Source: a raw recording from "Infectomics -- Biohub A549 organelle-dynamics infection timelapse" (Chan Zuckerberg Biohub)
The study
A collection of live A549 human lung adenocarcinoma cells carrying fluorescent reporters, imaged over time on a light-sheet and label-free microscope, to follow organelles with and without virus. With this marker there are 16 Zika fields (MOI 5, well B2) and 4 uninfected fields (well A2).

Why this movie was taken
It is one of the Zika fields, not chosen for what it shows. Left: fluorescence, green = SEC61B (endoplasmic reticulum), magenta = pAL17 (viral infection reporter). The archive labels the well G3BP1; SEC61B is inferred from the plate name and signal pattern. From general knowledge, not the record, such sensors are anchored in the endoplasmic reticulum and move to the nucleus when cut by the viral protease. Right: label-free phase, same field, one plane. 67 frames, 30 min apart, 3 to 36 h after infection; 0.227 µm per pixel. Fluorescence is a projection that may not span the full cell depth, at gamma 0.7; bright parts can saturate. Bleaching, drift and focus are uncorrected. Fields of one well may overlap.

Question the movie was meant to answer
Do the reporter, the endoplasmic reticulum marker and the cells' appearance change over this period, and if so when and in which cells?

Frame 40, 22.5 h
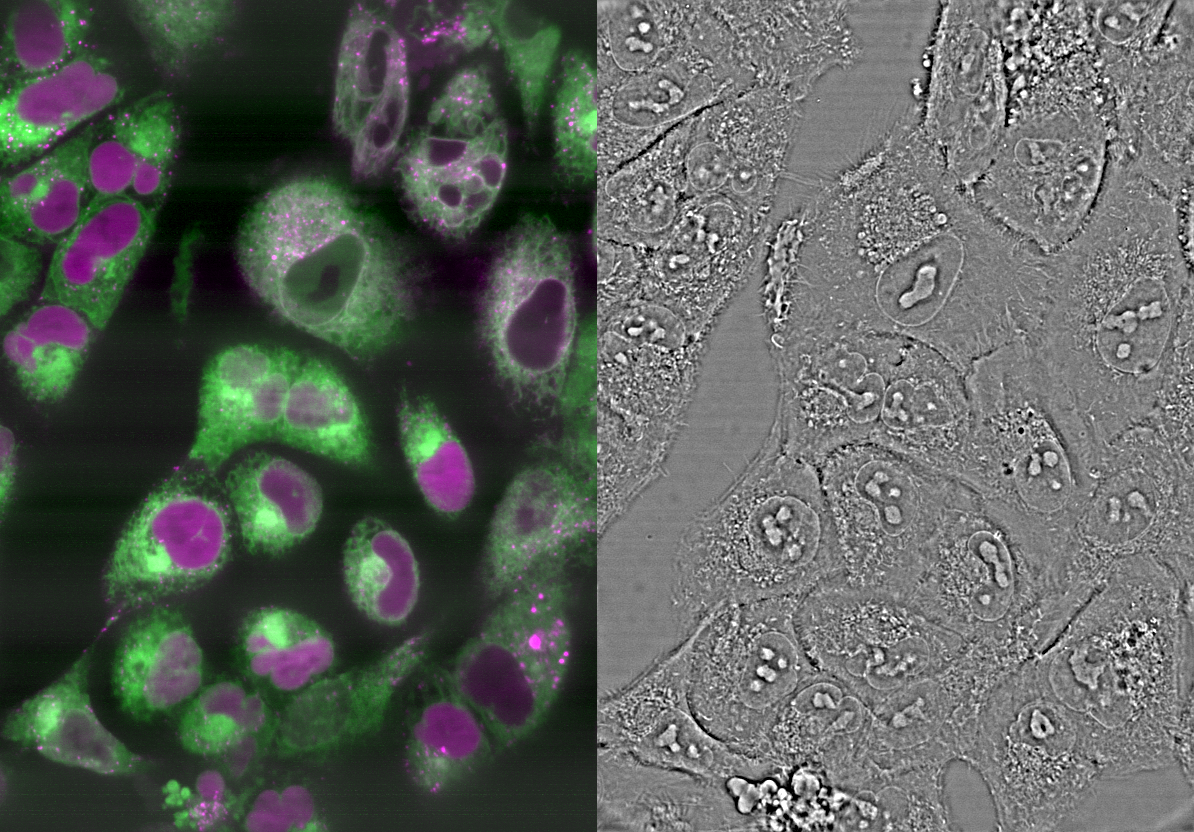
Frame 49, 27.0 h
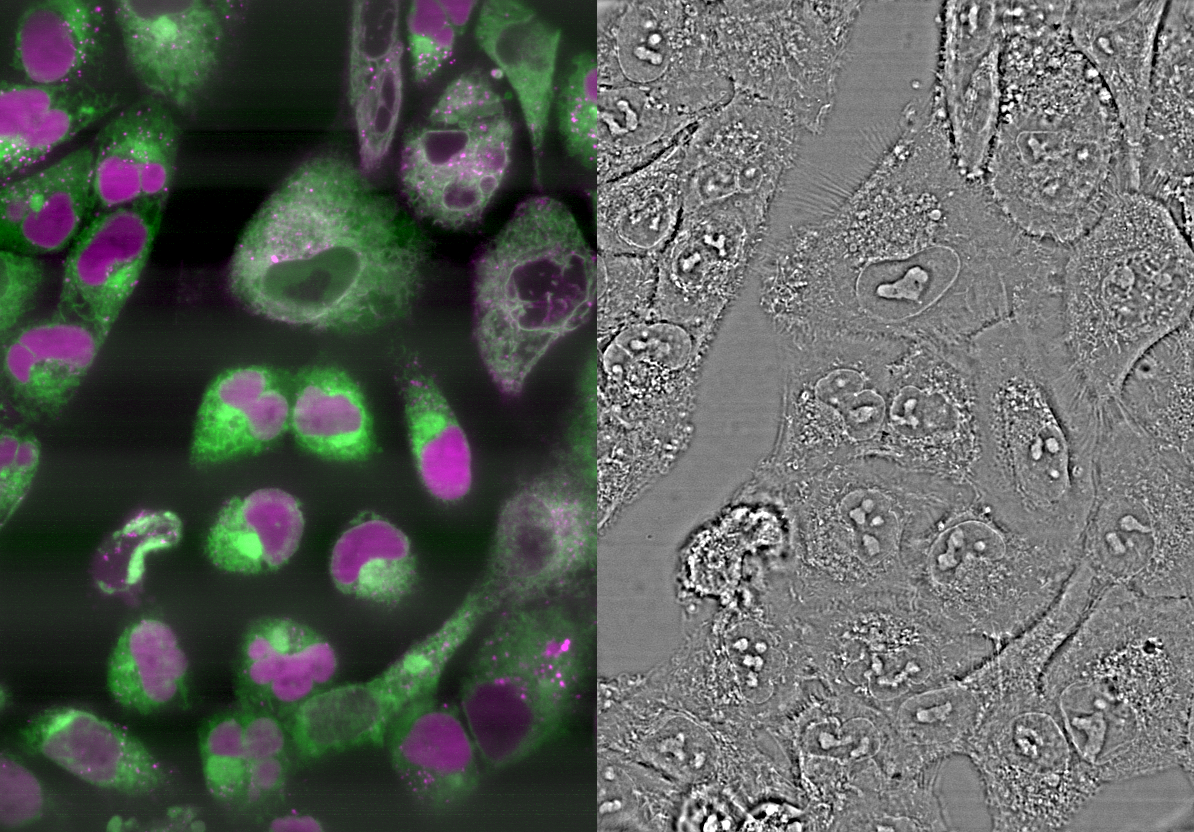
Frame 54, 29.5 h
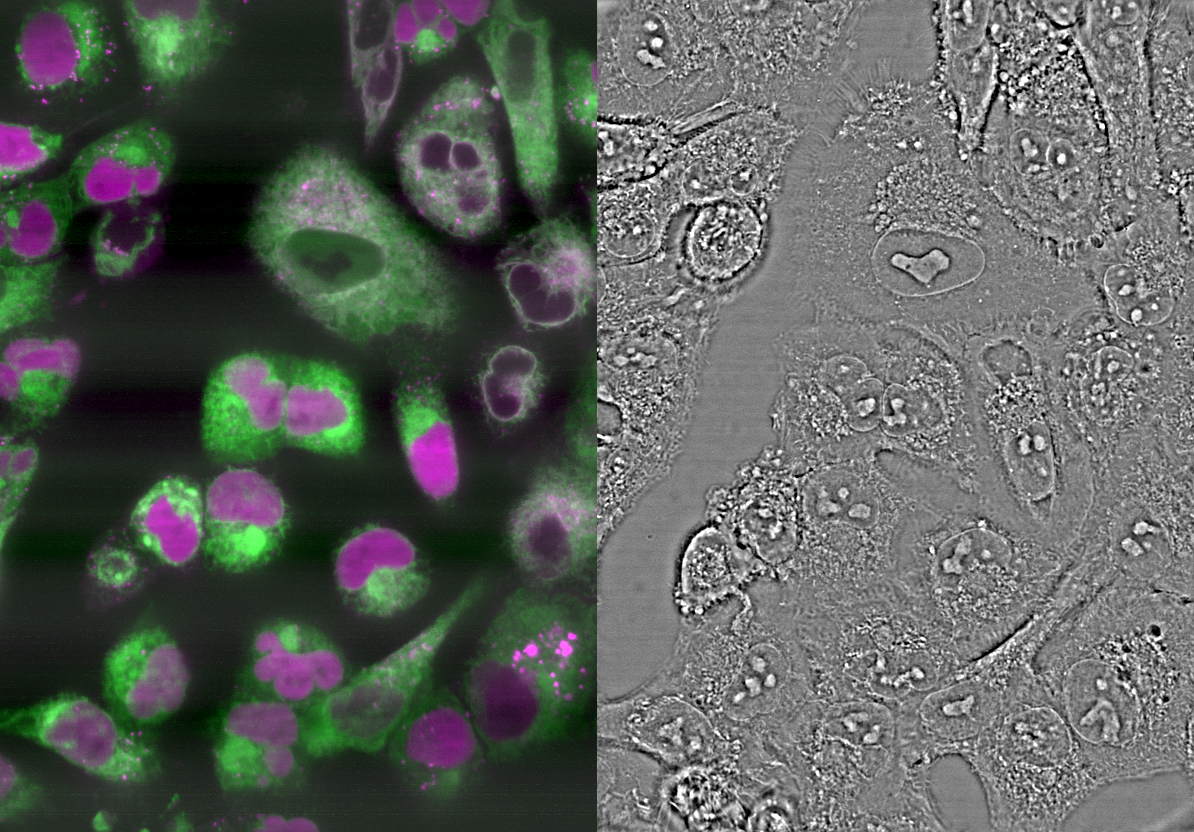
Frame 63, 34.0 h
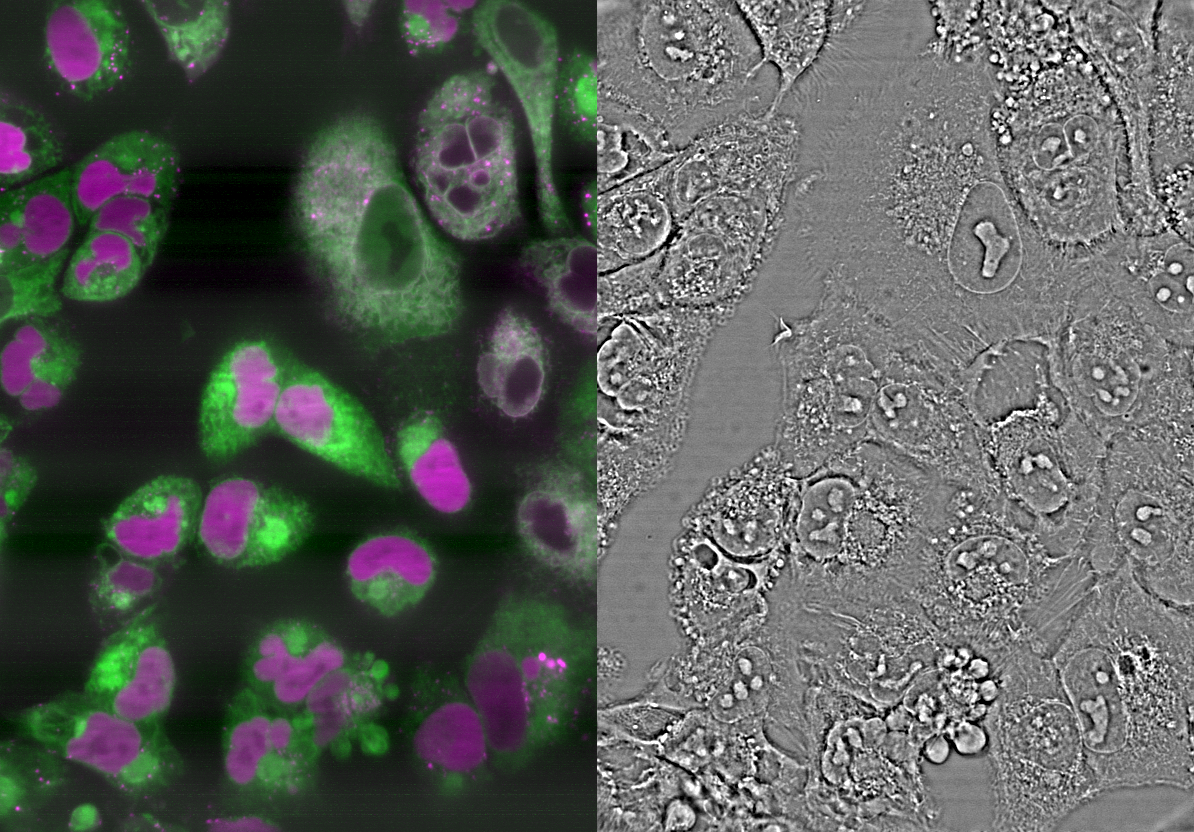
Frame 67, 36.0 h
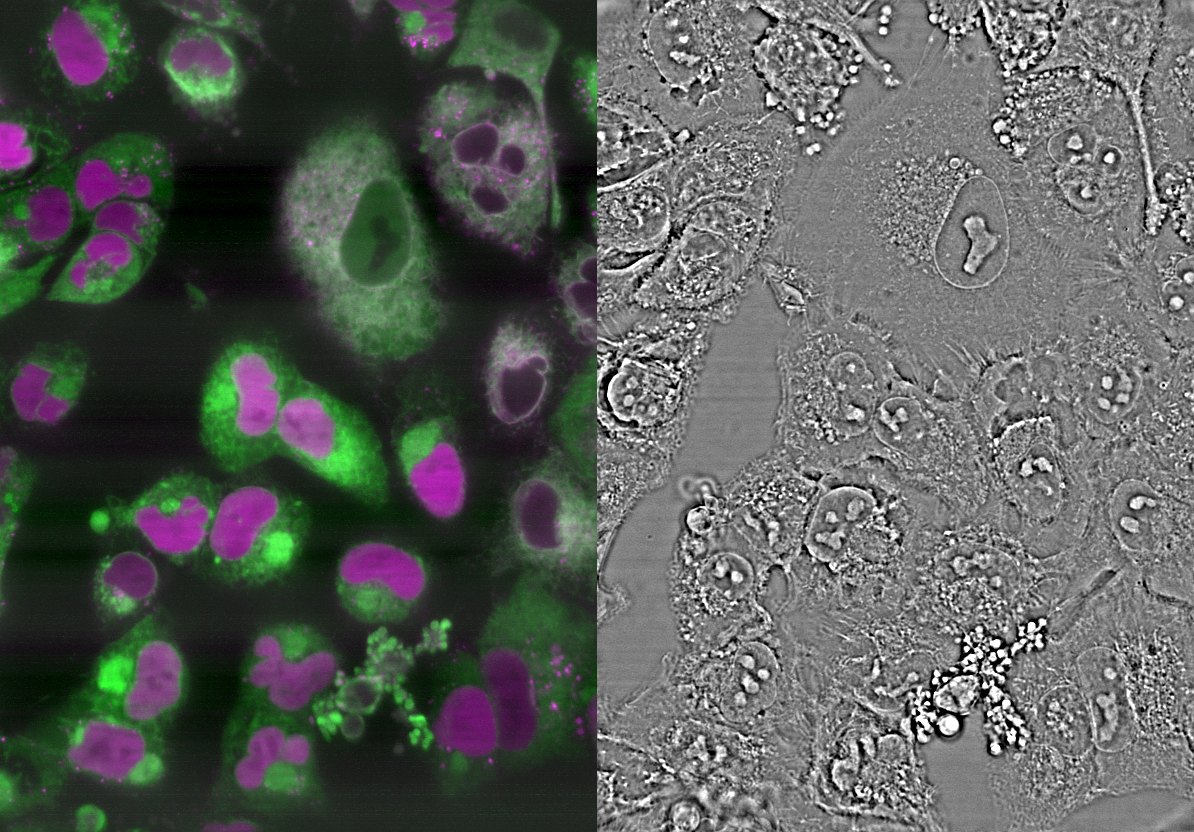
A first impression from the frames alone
A compact ER mass may survive mitosis undispersed and pass mainly to one daughter. Seen: before mitosis this cell has a dense SEC61B mass beside its nucleus. When the reporter disperses at 24.5-26.5 h, SEC61B is gathered in a bright clump on one side, not the even ring seen in the 10.5 h mitosis. After a long rounded phase the products look unequal: one soon has bright ER and a reporter-filled nucleus, and the companion stays small and dim, then gains a round nucleus with weaker reporter and less ER by 36 h. Inference: virus-remodelled ER may resist mitotic dispersal, slow division and be inherited asymmetrically, so one infected cell gives daughters with different viral loads. The second long mitosis (28-30 h) kept ER around a cleared centre, so this may be cell-specific. The notes mention the clumped ER but not its possible inheritance.

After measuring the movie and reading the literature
One-sided ER during division of Zika-sensor-positive cells
In three of four dividing cells with a switched-on Zika sensor, the endoplasmic reticulum stayed on one side instead of forming the usual ring, and one offspring then showed up to two to three and a half times more of it, though whether the virus causes this was not tested.

The tests that would settle this could not be run: volume-integrated ER, a viral stain, and blind scoring. What follows is four reporter-positive divisions from one Zika well, seen in projection.

When an ordinary A549 cell divides here, its endoplasmic reticulum forms a ring around the cleared spindle region. In 15 uninfected and 14 reporter-negative mitoses no more than 51-64% of SEC61B lay in any half of the cell.

Three of four reporter-positive cells broke this pattern; without the index cell, two of three. The index cell had a compact ER mass against a reporter-filled nucleus. From 25 to 26.5 h the ER stayed as a one-sided block, 85-87% in one half. The movie's second late mitosis, which the first reader took as a counter-example, is a one-sided cap, 71-73%. In another Zika field a third cell kept its ER on one side for about 4 h, 67-73%, only just above the controls. The fourth, without a discrete mass, formed a normal ring, 58-60%. This suggests that the mass matters, but it is one cell against three, judged by eye after the fact.

Unequal inheritance is less secure. Peak daughter ratios were 2.3, 3.5 and 2.6, against 1.02-2.06 in ten control pairs. However, the index pair started at 1.34 and ended at 1.46, inside the control range; its mass was stretched and divided, not passed intact; one uninfected pair reached 2.06; and in the third cell, and for a time in the index cell, the reporter was as unequal as the ER, so unequal cytoplasm may explain part. Only the second cell had clearly unequal ER with nearly equal reporter. The projection could create or inflate such ratios, because the index cell's summed signal fell by about 40% on rounding. It is less likely to have made the mitotic polarity, which persisted over several frames in each cell. Slowed division is not supported: uninfected and reporter-negative cells also stayed round for hours.

The record has no paper. The nearest paper that I opened shows asymmetric mitotic ER and unequal inheritance after RTN4 knockout (PMC13337110); aggresomes can pass to one daughter (PMC1750924). Perinuclear concentration of ER by flaviviruses is published (PMC10754076, abstract only). What may be new is the link: an infected-cell ER mass persisting on one side through mitosis. That Zika causes it, that the mass is the replication compartment, and that viral load is split with it are all untested. Deciding work: three-dimensional SEC61B in sister pairs, double-stranded RNA and NS3 staining, and blind scoring of all 16 Zika fields.

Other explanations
1. Disturbed mitosis of sick or multinucleated cells, ER polarity secondary. For: blebbing in A, unequal product size in C, very long mitoses in all wells. Against: long-rounded uninfected and reporter-negative cells keep an even ring (0.52 and 0.61). 0.2.
2. Projection, tilt or saturation. It could produce or inflate daughter ratios: depth may be cut, signal fell on rounding, and A's ratio changed from 1.34 to 2.2 to 1.46 without a division. 0.4 as main source of the ratios. It is less able to produce the mitotic polarity, which lasts 3-8 frames per cell while reporter still fills the ER-free side in A, and 29 controls under the same optics lack it. 0.08. A tilted spindle axis is not excluded for C.
3. Unequal cytokinesis sharing all cytoplasm. For: C 2.6 for ER and 2.8 for reporter; A 2.1-2.3 for ER and 2.3-2.6 for reporter at frames 51-52; an uninfected pair at 2.06 and 2.02; C's small product shows no clear nucleus. Against: B; and A at frame 50 (ER 1.34, reporter 0.93). 0.35 as major contributor.
4. Selection by me: C was noticed because it looked one-sided, and unscored edge or small mitoses exist. It weakens the frequency, not the existence of the three cases.
5. Centrosome-bound aggregate or SEC61B-overexpression whorl. For: aggresomes associate with one spindle pole (PMC1750924). Against: none recognised in the uninfected mitoses viewed. 0.1.

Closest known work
Nearest opened: PMC13337110 (passages). RTN4 knockout in HeLa gives asymmetric metaphase ER and unequal ER between telophase daughters. Same: both parts of the phenotype. Differs: gene knockout, no infection and no pre-existing mass. Left as new: the same kind of ER asymmetry seen in reporter-positive cells of a Zika-infected well.
PMC1750924 (opened, passages): aggresome-bearing human cells divide and one daughter inherits the aggresome. Same logic; protein aggregate, not ER or virus.
PMC9640912 (opened, passages): live ER and protease reporter in dengue infection; my term search returned no passage on dividing cells.
PMC5850402 (opened, passages): Zika reporter in A549 cells; proposes studying mitosis with it.
PMC10754076 (NOT opened, abstract opening): flaviviruses gather host ER into perinuclear main replication compartments. Same: the interphase mass. Its full text could mention division; unchecked.
PMC7708840 (not opened, abstract): Zika dense tubular ER matrix.
PMC5180086 (not opened, abstract): Zika mitosis abnormalities in neural progenitors.

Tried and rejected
Rejected: the mass passes intact to one daughter; the second mitosis is a normal counter-example. Not supported: slow mitosis specific to the mass.
Went against the reading: cell D is not polarised; A's daughter ratio is inside the control range at separation and at the end; an uninfected pair reaches 2.06; reporter is as unequal as ER in C and at frames 51-52 in A; C exceeds controls narrowly.
Weak points of method: hand-placed circles, some off centre; control mitoses one frame each, target cells several; reporter status and premitotic mass judged by eye; small, edge and some other mitoses left out; fields of one well may overlap; all infected cells come from one well.

